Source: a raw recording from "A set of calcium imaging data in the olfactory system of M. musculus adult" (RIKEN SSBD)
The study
In vivo two-photon GCaMP imaging in adult mice, from sensory neurons to olfactory bulb mitral/tufted (M/T) cells, comparing activity during nasal airflow and during odors at several dilutions. This is one of many recordings, not chosen for what it shows.

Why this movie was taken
It is a benzaldehyde 1:100 trial under continuous nasal airflow, in a series that also has valeraldehyde and periodic artificial sniffs (one per 0.6 s). Odor and airflow are inferred from file labels; the odor itself may be pulsed. The signal is from M/T cells, inferred to be dendrites in glomeruli; the GCaMP variant is not recorded. Both panels show the same 509 x 24 µm strip, 0.66 µm per pixel. Top: fluorescence in gray, fixed contrast. Bottom: dF/F against the mean of 47-52 s: black no change, red +30%, yellow +80%, white +150% or more, blue -25%, cyan -50%. There are 207 frames, 0.106 s apart, each the mean of 3 scans, covering 47.0-68.8 s of a 76 s recording. Odor onset is not recorded; about 54 s is inferred from other trials. The 4 µm blur limits fine detail, detector offset is not subtracted, and motion and bleaching are uncorrected.

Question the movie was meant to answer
Does M/T cell calcium signal change around odor delivery under continuous airflow, and if so where along the strip, when and in which direction?

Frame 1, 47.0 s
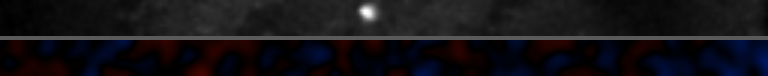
The strip probably cuts through several neighbouring glomeruli in the olfactory bulb, where sensory axons carrying the same receptor release glutamate onto the apical dendritic tufts of mitral and tufted (M/T) cells. When the dendrites depolarise and spike, calcium enters through voltage-gated channels and glutamate receptors, and GCaMP brightens. Periglomerular and other interneurons feed inhibition back, so in other recordings an odor excites some glomeruli and suppresses others. Airflow matters too, because many mouse sensory neurons also respond to mechanical pressure (PMC13116878), so steady flow can set a tonic drive that odor then adds to or opposes. This trial asks which way benzaldehyde pushes M/T calcium under that flow.

For now the M/T cells appear to be at baseline. Resting GCaMP signal is dim and diffuse, as expected for interwoven fine dendrites, with only slightly brighter stretches and no clear glomerular borders. Departures from the 47-52 s mean are weak, patchy and of both signs, which fits shot noise and perhaps some spontaneous activity; no glomerulus-sized domain rises or falls together. One compact profile, at most about 9 µm wide at half brightness, exceeds the display range yet sits near its own mean. It could be a small cell body or swelling with high GCaMP or resting calcium, or a non-neuronal autofluorescent deposit; brightness alone does not show that it is active.

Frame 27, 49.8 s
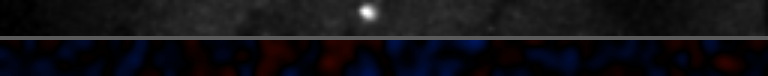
The M/T dendrites stay at baseline: under steady airflow and before the inferred odor onset, no part of the strip holds a calcium rise or fall. Weak departures of both signs reshuffle within about half a second. This interval lies inside the reference window, so values scatter around zero by construction, and a constant airflow drive would be hidden in that baseline.

The one hint of coordination is a faint rise across roughly 100 µm beside the bright profile near 48.0 s. It breaks up by 48.4 s, partly returns near 48.8 s and is gone by 49.8 s. That width would suit a glomerulus, whose M/T tufts share sensory input and are electrically coupled, so brief spontaneous co-activation is possible. But the rise is barely above the flicker, and slight tissue movement could mimic it.

The bright profile keeps its brightness and shape, giving no sign of calcium transients, though a quiet cell and an autofluorescent deposit would look alike here.

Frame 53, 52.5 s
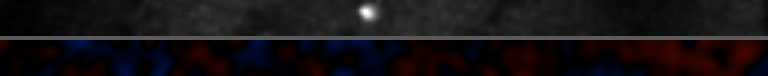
The M/T dendrites still show no sustained response, as expected if odor has not yet arrived. Tissue just beside the bright profile rises faintly over about 60 µm at 50.2 s, is near its mean by 50.7 s and dips below it at 51.1 s. Because such patches come and go in either direction, they weaken the case for the earlier faint rise as glomerular co-activation. At 51.1 s most of the strip is slightly low together, which slight movement in depth or a fluctuation in detected light would explain more simply than inhibition acting across several glomeruli at once.

At 52.5 s, just outside the reference window, one end of the strip is faintly raised over roughly 100 µm. That is a plausible glomerular width, but the rise is weak and new, and it includes dim tissue where a few extra photons make a large fractional change. Only persistence would make it a candidate for M/T activation. The bright profile stays steady.

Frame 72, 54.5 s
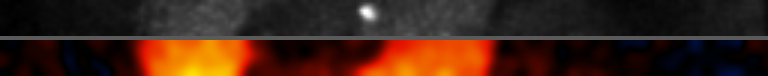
Odor-driven excitation has probably reached two groups of M/T dendrites. Still at baseline through 54.4 s, by 54.5 s two domains roughly 70-75 µm wide have risen together, one by about 55-60%, the other, beside the bright profile, by about 45%. Their width and sharp edges suggest two glomeruli whose sensory axons release glutamate onto the shared tufts, letting calcium enter through spikes and receptors. Electrical coupling and external tufted cells could help recruit each tuft as a unit.

Tissue between them rises only weakly, perhaps from passing dendrites or out-of-focus light, and the outer stretches stay near baseline, so the response is selective. No clear suppression appears yet. The onset fits the inferred odor time. A flow change at valve switching could contribute, but valeraldehyde trials in this field excite a different set of glomeruli, so most of the pattern probably depends on the odor. Movement is unlikely because the bright profile stays put; it barely changes, which favours a deposit or inactive cell. The end-of-strip rise at 52.5 s was gone by 52.7 s, so it was flicker.

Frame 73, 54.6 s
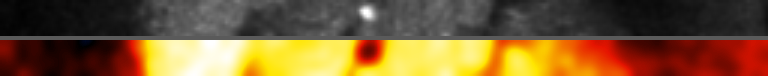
Excitation spreads to more M/T dendrites within a single 0.1 s step. The first domain climbs to about 130-150% and the second to about 100%. The tissue between them, almost flat at 54.5 s, jumps to about 100%, so my earlier reading of it as passing dendrites or out-of-focus light looks too weak: it is probably a glomerulus responding in its own right. Beyond the second domain, a further stretch about 85 µm wide rises to roughly 60-90%, behind a narrow, less responsive border that could be an interglomerular gap.

This staggered start probably reflects sensory neurons whose receptors bind benzaldehyde less strongly reaching threshold later as odor builds up; lateral excitation or a flow change could also contribute. One end of the strip stays near baseline and the other rises only about 20-35%, so selectivity persists but is broader than it first appeared. The bright profile stays in place and rises little, arguing against movement.

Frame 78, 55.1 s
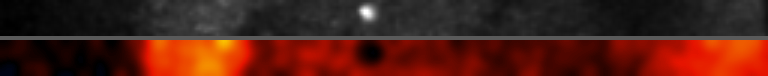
Excitation proves brief and staggered: each group of M/T dendrites fires its own short calcium transient. The first domain and the one beside the bright profile peak near 54.6 s, the tissue between them near 54.7 s, and the far end only at 54.8-54.9 s, at roughly 110-130%. The opposite end reaches about 40-50% near 54.8 s and is back at baseline by 55.1 s. My earlier view that the outer stretches are spared was premature; glomeruli now differ mainly in latency, size and duration.

By 55.1 s most tissue has dropped to about 10-25%, while the first domain holds near 50% and the far end near 40%. Such a fast fall probably means M/T firing stopped while calcium was cleared, through feedback inhibition from periglomerular and granule cells, the end of an odor pulse, or receptor adaptation. A repeat would favour pulsed or breathing-linked input. The bright profile returns to its mean with its surroundings, so its small rise was probably their stray light.

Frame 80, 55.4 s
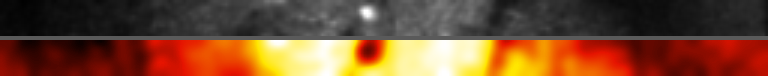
M/T dendrites fire a second calcium transient, about 0.75 s after the first began. The two neighbouring domains flanking the bright profile rise together from roughly 20% to 80-100% by 55.3 s and 120-150% by 55.4 s. They stop at the same sharp border as before, which supports a glomerular boundary. The stretch beyond it had returned to baseline, then climbs to 50-80% one frame later, again lagging its neighbour.

The first domain, which led and peaked highest before, now only drifts from about 50% toward 35-40%, and the far end keeps falling. A whole-strip flow or movement artefact would not reorder glomeruli this way. Recurrence weakens simple receptor adaptation as the reason the first transient ended. It fits pulsed or breathing-linked input, though external tufted cells can burst rhythmically in slices, so a circuit rhythm is possible. The first domain may be inhibited, adapted or simply late.

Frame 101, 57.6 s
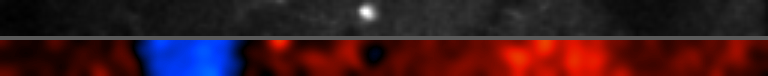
The M/T dendrites that responded first switch from excitation to suppression, while their neighbours keep pulsing. That domain falls below baseline by 55.7 s, rises briefly to about +9% near 56.0 s, then sinks a little further between pulses, to about -22% by 57.6 s. It climbs back with each of its neighbours' waves, to near baseline at 56.6 s and about -5% at 57.3 s, so suppression builds beneath a weak rhythm. Its sharp borders and 60-65 µm width point to one glomerulus, so it was not simply late.

A drop below baseline implies tonic activity beforehand. Airflow is a likely source: in companion trials with periodic airflow, this glomerulus follows the flow more strongly than any other in the strip. Periglomerular and short-axon cells may now inhibit this tuft, or benzaldehyde may silence or desensitise its sensory neurons; calcium alone cannot separate these.

The domains flanking the bright profile fire three more waves, peaking near 56.0, 56.6 and 57.2 s and falling deeply between them, while the far end follows about 0.1-0.2 s after the leader. A spacing of about 0.6 s favours rhythmic input. By 57.6 s they are down to about 12%: a trough or the response ending.

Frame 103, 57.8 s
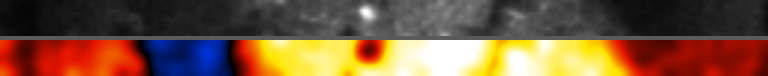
Another wave of excitation sweeps the M/T dendrites, so 57.6 s was a trough and the response had not ended. The domain just beyond the bright profile leads, reaching about 80% at 57.7 s and 130-150% at 57.8 s; its neighbour on the other side of the profile follows from about 40% to about 100%. The stretch past the sharp border is still near 20% at 57.7 s, then jumps to roughly 100-140% one frame later. It lagged its neighbour in the earlier transients too, so the order probably reflects when each glomerulus's sensory input crosses threshold. A pulse about 0.6 s after the activity at 57.2 s fits rhythmic input.

The suppressed glomerulus stays below baseline while its neighbours surge, easing from about -20% to -10%. Its middle eases as well as its margins. Light from active neighbours should not reach that far: in valeraldehyde trials of this field, glow from a strongly pulsing glomerulus falls to a few percent within 10-15 µm of its border. A weak pulsed input of its own is therefore more likely, while inhibition or silenced sensory axons hold the level down. Tissue beyond it rises to about 30-40%, so the suppression is local.

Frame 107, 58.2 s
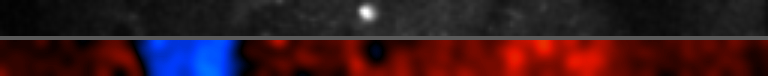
The wave of M/T excitation runs its course and collapses within about 0.4 s, ending in sequence as it began. The domain that led is already falling at 57.9 s, when the stretch past the sharp border peaks near 110-140%, the far end jumps from about 20% to 50-70%, and the tissue beyond the suppressed glomerulus peaks near 50-60%. By 58.2 s most tissue is down to about 10%; the stretch past the border falls last, at 20-25%. Sensory input has probably paused between pulses, perhaps helped by feedback inhibition, and calcium is cleared quickly.

The suppressed glomerulus does the reverse of what phasic lateral inhibition predicts: it is least suppressed, about -10%, as its neighbours peak, and returns to about -25% as they quiet. The easing reaches its centre, beyond the spread of light from neighbours, so weak rhythmic input of its own is the better reading, although overlying dendrites could add to it. The deeper drop that persists between pulses fits silenced sensory axons or sustained inhibition better than a beat-by-beat brake. In other imaging of glutamate and M/T calcium together, M/T suppression nearly always came with reduced glutamate input (PMC8059884), which leans toward the axons.

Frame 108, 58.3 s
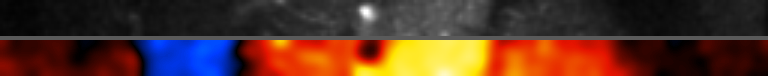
The M/T dendrites begin another wave of excitation, with the same glomerulus leading. The domain just beyond the bright profile jumps from about 13% to 90-105% in one 0.1 s step, so its tuft was probably recruited as a unit by a fresh burst of glutamate from its sensory axons. Its neighbour on the other side of the profile reaches about 40-45%. The stretch past the sharp border rises only from about 25% to 40%, and the far end is still near baseline, as expected if they lag again.

This upstroke comes about 0.6 s after the last one. The repeated order and spacing point to a shared rhythm. Pulsed delivery of the odor is its likely source: valeraldehyde trials under the same continuous flow pulse at nearly the same interval, whereas breathing would not be expected to keep such regular time across trials.

The suppressed glomerulus stays near -21%, but this does not yet test its neighbours' influence, because the tissue touching it is still weakly active, at about 10-25% on one side and near 10% on the other. The strongly active leader lies some 90 µm away. A late, weak input of its own would fit the delay seen in the previous wave.

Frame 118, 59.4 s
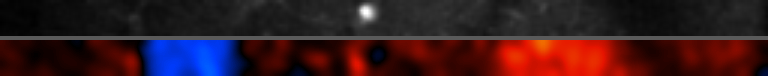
The M/T dendrites complete one wave of excitation and fire another, and the spacing is now revealing. The lagging stretch past the sharp border holds about 115-130% through 58.5 s as the leading domain fades to 77%. Tissue outside the suppressed glomerulus falls to about 5-20% by 58.9 s, then surges by 59.0-59.1 s and is mostly quiet again by 59.4 s. The leader peaks near 57.8, 58.4 and 59.0 s, a period of about 0.62 s, close to the artificial-sniff interval used elsewhere in this series. The strip showed no such rhythm before odor, although M/T cells here do follow periodic airflow clearly when it is applied. Two benzaldehyde and two valeraldehyde trials under continuous flow share this period and start within about 0.2 s of one another, so odor delivered in pulses is much likelier than breathing or a circuit rhythm. The stretch past the border again falls last, still about 30%, suggesting longer input or slower calcium clearance.

The suppressed glomerulus eases to about -5% with each wave, then returns to about -24%. Its middle eases by a similar amount across some 35 µm instead of fading away from its edges, as light from neighbours would. Weak excitation of its own, in step with the late-responding tissue, is the better reading.

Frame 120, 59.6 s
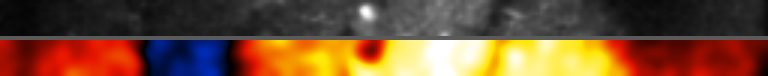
The M/T dendrites fire another wave of excitation, again in their fixed order. At 59.5 s the domain just beyond the bright profile has already climbed to about 40%, while the stretch past the sharp border is still falling to about 20% from the last wave. One frame later the leader is at 120-140% and that stretch at about 105%, with a less responsive seam between them that fits two separate tufts. The far end is still only about 15-20%.

This wave starts about 0.6 s after the last, supporting a regular external drive. Five seconds into the response, glomeruli differ in how well they hold up. The leader and the stretch past the border still respond as strongly as at first, so their sensory neurons have not strongly adapted. The tissue between the profile and the suppressed glomerulus has declined, from peaks near 120% in the early waves to about 90% in the last one, and far-end peaks have halved to about 50%. A second benzaldehyde trial shows the same selective decline. Receptor-specific adaptation is a likely cause, since longer odor exposure in other work habituates M/T responses mainly at the periphery (PMC4585128); growing inhibition could add to it.

The suppressed glomerulus stays near -24% at 59.5 s, then eases to about -8% as adjacent tissue rises to 30-60%, consistent with weak phasic input beneath sustained suppression.

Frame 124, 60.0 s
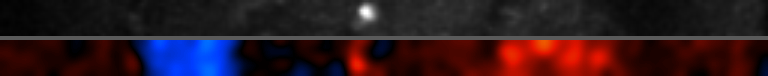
The M/T dendrites finish this wave in their usual sequence. The leading domain is already falling at 59.7 s, while the stretch past the sharp border peaks near 120-140% and the far end jumps to about 50%. By 60.0 s the leader is at 5-10% but that stretch still holds about 25%, so its later decline is reproducible: longer sensory input, or slower calcium clearance.

The tissue between the suppressed glomerulus and the bright profile now empties to baseline between waves, the end of a gradual slide from troughs of about 20-30% in the early waves to 10%, 5% and 0%. Its peak this time is only about 70%. Peaks and troughs sinking together suggest that a slow suppression, or loss of tonic drive, is building beneath its pulses. Other domains change their troughs much less over the last few waves, so this is not a general fading of the odor drive.

The suppressed glomerulus eases to about -3% at 59.7 s, then returns to about -22% overall and -30% or lower at its deepest, much as in earlier troughs. This still fits weak phasic input beneath ongoing suppression. The paired rise and dip flanking the bright profile suggest a tiny sideways shift, about half a micrometre, rather than local activity.

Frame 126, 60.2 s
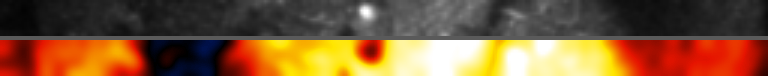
The M/T dendrites fire the next wave on schedule, so the odor drive continues. The domain just beyond the bright profile again leads, jumping from 5-10% to about 75% at 60.1 s, while the stretch past the sharp border reaches only about 35%. One frame later they reach roughly 135% and 127%. The upstroke falls about 0.6 s after the last one, which again favours a regular external drive.

Tissue between the profile and the suppressed glomerulus stays near baseline at 60.1 s despite its strongly active neighbour, then reaches about 75%, well below its early peaks. Separate sensory inputs with different latencies probably explain this better than spread of the leader's light.

The suppressed glomerulus holds at about -22% through the leader's rise, then eases to around baseline along with the late-responding tissue on either side. Light from those neighbours can lift its margins, but its middle rises too, from about -25% to -3%, so weak late input of its own is likelier. It still gains far less than the glomeruli around it.

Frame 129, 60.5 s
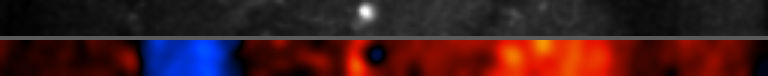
The M/T dendrites bring this wave to an end quickly, and the way it ends helps with one open question. The domain just beyond the bright profile falls steeply with each 0.1 s step, from about 135% to 85%, 40% and then 15%, so its firing has probably stopped, leaving calcium clearance and GCaMP unbinding. The stretch past the sharp border stays near 115-125% until 60.3 s, then falls to about 75% and 40% at nearly the same fractional rate. That one-step delay favours later or longer sensory input over the slower calcium clearance I had also offered. The far end peaks at about 50% at 60.3 s, late as before.

The suppressed glomerulus sinks from about 0% to -18% as adjacent tissue quiets, and its low zone widens on both sides, from about 45 to 67 µm between 60.3 and 60.5 s. Neighbouring excitation may therefore mask its margins, through light spread or overlapping dendrites, while suppression persists between pulses.

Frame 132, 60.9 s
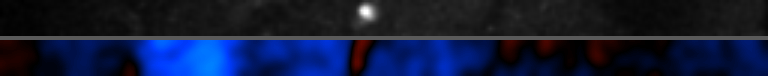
The M/T dendrites miss a beat. The domain just beyond the bright profile should have fired again near 60.7 s, but it slips below baseline instead, and no glomerulus has started a new wave by 60.9 s. The stretch past the sharp border simply drains, from about 40% through 18% to baseline, again last to fall. After ten waves the odor has probably ended, about 6 s after the response began. One skipped pulse would look the same so far, but the other continuous-flow trials in this series also stop after ten.

The two domains flanking the profile now lie about 12-14% below their pre-odor level, with smaller dips of about 5% at the ends of the strip. Lingering inhibition, afterhyperpolarisation or reduced tonic airflow drive to sensory neurons could cause this; bleaching or a small depth shift, previously hidden by excitation, could contribute.

The suppressed glomerulus deepens to about -28% overall, and to about -35% at its lowest, with its neighbours quiet, so its suppression does not need their ongoing excitation and outlasts the last wave. The narrow rise beside the profile persists, which fits a slight sideways shift.

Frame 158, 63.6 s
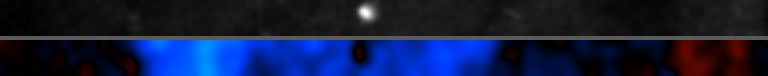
The odor response has ended, and the M/T dendrites settle into a glomerulus-specific after-suppression. No new wave appears through 63.6 s, several 0.6 s periods after the last, so a single skipped pulse is ruled out.

The domains flanking the bright profile sink from about -13% to about -20% by 61.6 s, then hold. This low zone stops at the same sharp border as before; tissue beyond it dips to about -11% near 61.5 s and is back at baseline by 63.5 s, so the general bleaching or depth shift I suggested at 60.9 s cannot explain most of it. A second benzaldehyde trial starts from the same resting brightness and repeats these dips almost exactly, which also argues against bleaching. Nor is afterhyperpolarisation enough: valeraldehyde excites the domain just beyond the profile at least as strongly, yet leaves it only about 10% low for a second or so. Airflow-driven tonic input may have weakened in selected sensory neurons, or local inhibition may persist.

The first-responding glomerulus stays at about -28%, so its suppression outlasts the waves by nearly 3 s. The far end rises weakly from about 62 s, to 5% and then roughly 10-15% by 63.5 s; its persistence hints at disinhibition or rebound, though slow drift is possible.

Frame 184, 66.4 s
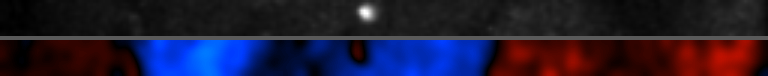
With no odor waves returning, the M/T dendrites diverge slowly, glomerulus by glomerulus. Tissue between the first-responding glomerulus and the bright profile recovers from about -20% to roughly -8% by 66.4 s, while the domain just beyond the profile stays near -20%. These two fell together, so their tonic drives probably recover independently, which argues against one shared inhibitory signal. The first-responding glomerulus remains at about -28%, some 6 s after the last wave. Lasting desensitisation of airflow-sensitive axons, lingering benzaldehyde or prolonged inhibition could each hold it down.

The stretch past the sharp border climbs from about baseline to 10-15%, and the brightest part of the far end reaches about 25-30% near 65.4-65.9 s before easing slightly. Bleaching cannot produce these rises. Slow depth drift is also unlikely as the main cause, because a second benzaldehyde trial shows both rises on a similar schedule, whereas valeraldehyde trials leave the far end flat. Disinhibition or a stronger airflow drive to these glomeruli fits better. The slow climb, with no 0.6 s beat, suggests altered tonic activity rather than renewed odor pulses.

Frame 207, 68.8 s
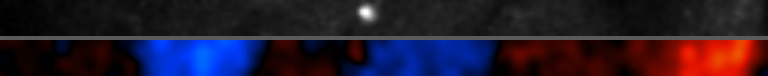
The M/T dendrites end the recording without returning to their pre-odor state, each domain following its own course. The tissue between the first-responding glomerulus and the bright profile reaches baseline by 67.5 s and then stays within about 3% of it, while the domain beyond the profile eases only to about -13%, so their recoveries remain separate. The first-responding glomerulus has barely begun to recover, from about -28% to -24%, more than 8 s after the last wave. Prolonged sensory desensitisation or loss of airflow-driven input seems likelier to me than fast synaptic inhibition: in a companion trial with periodic airflow, benzaldehyde nearly abolished this glomerulus's strong airflow-locked rhythm for several seconds. Calcium in M/T cells still cannot exclude inhibition.

The far end fluctuates, dipping to about 10-15% at 66.8 s, regaining 20-25% by 67.5 s and reaching about 30-35% across roughly 40-50 µm at 68.8 s. Such ups and downs fit irregular tonic firing, perhaps disinhibited, better than slow depth drift, though the last jump may be transient. The stretch past the sharp border holds near 10%. The odor response thus left opposite-signed aftereffects in neighbouring glomeruli, with no sign of renewed pulses.

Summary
In the olfactory bulb, sensory axons excite the M/T tufts of each glomerulus, local interneurons inhibit them, and GCaMP reports the resulting calcium. From 47 to 54.4 s, M/T dendrites showed only weak, unstable fluctuations. At 54.5-54.9 s, excitation spread across the strip, with domains of probable glomerular width starting and peaking at different times. The first responder reached about 130-150%, fell below baseline by 55.7 s and stayed suppressed, easing only briefly with each later wave. The strip fired ten waves in all, from 54.5 to 60.2 s, about 0.62 s apart. After the first, their order was fixed: the domain just beyond the bright profile led, the stretch past the sharp border followed, and the far end came last. Those first two stayed above 100%, while the tissue on the other side of the profile declined from about 120% to 70-75% and the far end from 100% to about 50%. The wave due near 60.7 s never came. Afterwards the first responder stayed at about -25 to -30%, the former leader settled near -20% and eased to -13%, and the far end rose unevenly to about 30-35%.

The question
Yes: M/T calcium changed strongly near the inferred odor onset, in both directions. Excitation began at 54.5 s and, by 55.1 s, was fading everywhere, slowest in the first responder and far end. At 58.3 s the leading domain was near 100% while the first responder was at about -21%; at 60.2 s most of the strip was excited, with that glomerulus only back at baseline. At 68.8 s opposite-signed aftereffects remained. A second benzaldehyde trial repeats the waves, the suppression and the aftereffects, and valeraldehyde under the same flow gives a different pattern, so most of this is odor-specific. Odor timing is still inferred, no airflow-only trial was available for comparison, and fluorescence cannot separate sensory drive from inhibition. The close repeat makes bleaching or slow drift an unlikely cause of the late changes.

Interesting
1. The first responder switched from strong excitation to suppression within about 1.2 s, and this outlasted the last wave by more than 8 s. With periodic airflow, this glomerulus follows the flow more than any other in the strip and nearly loses that rhythm during benzaldehyde, so loss of airflow-driven sensory input is a good candidate. In other work M/T suppression usually accompanies reduced glutamate input (PMC8059884). The switch is well supported, its cause is not: inhibition remains possible. Image axons and M/T cells together, with and without airflow, and block inhibition locally.

2. Ten waves came about every 0.62 s in a repeatable order, despite the continuous-airflow label. Other continuous-flow trials share the rhythm, with starts within about 0.2 s, and no such rhythm precedes or follows odor, so pulsed odor delivery is much likelier than breathing. Receptor sensitivity may set the order. I am confident of the rhythm and fairly confident of an external source. Record odor concentration at the nose and respiration, vary the pulse interval, and test whether dilution changes the latencies.

3. After the waves, neighbouring domains recovered separately while the far end rose without the 0.6 s beat. Valeraldehyde drove the leading domain at least as strongly but left little after-suppression, so strong excitation alone does not cause it. Tonic drive may be reset glomerulus by glomerulus, with disinhibition in some. My confidence is moderate, since the pattern repeats in a second trial but its mechanism is unseen. Repeat with blank trials, a calcium-insensitive reference fluorophore and longer recordings.

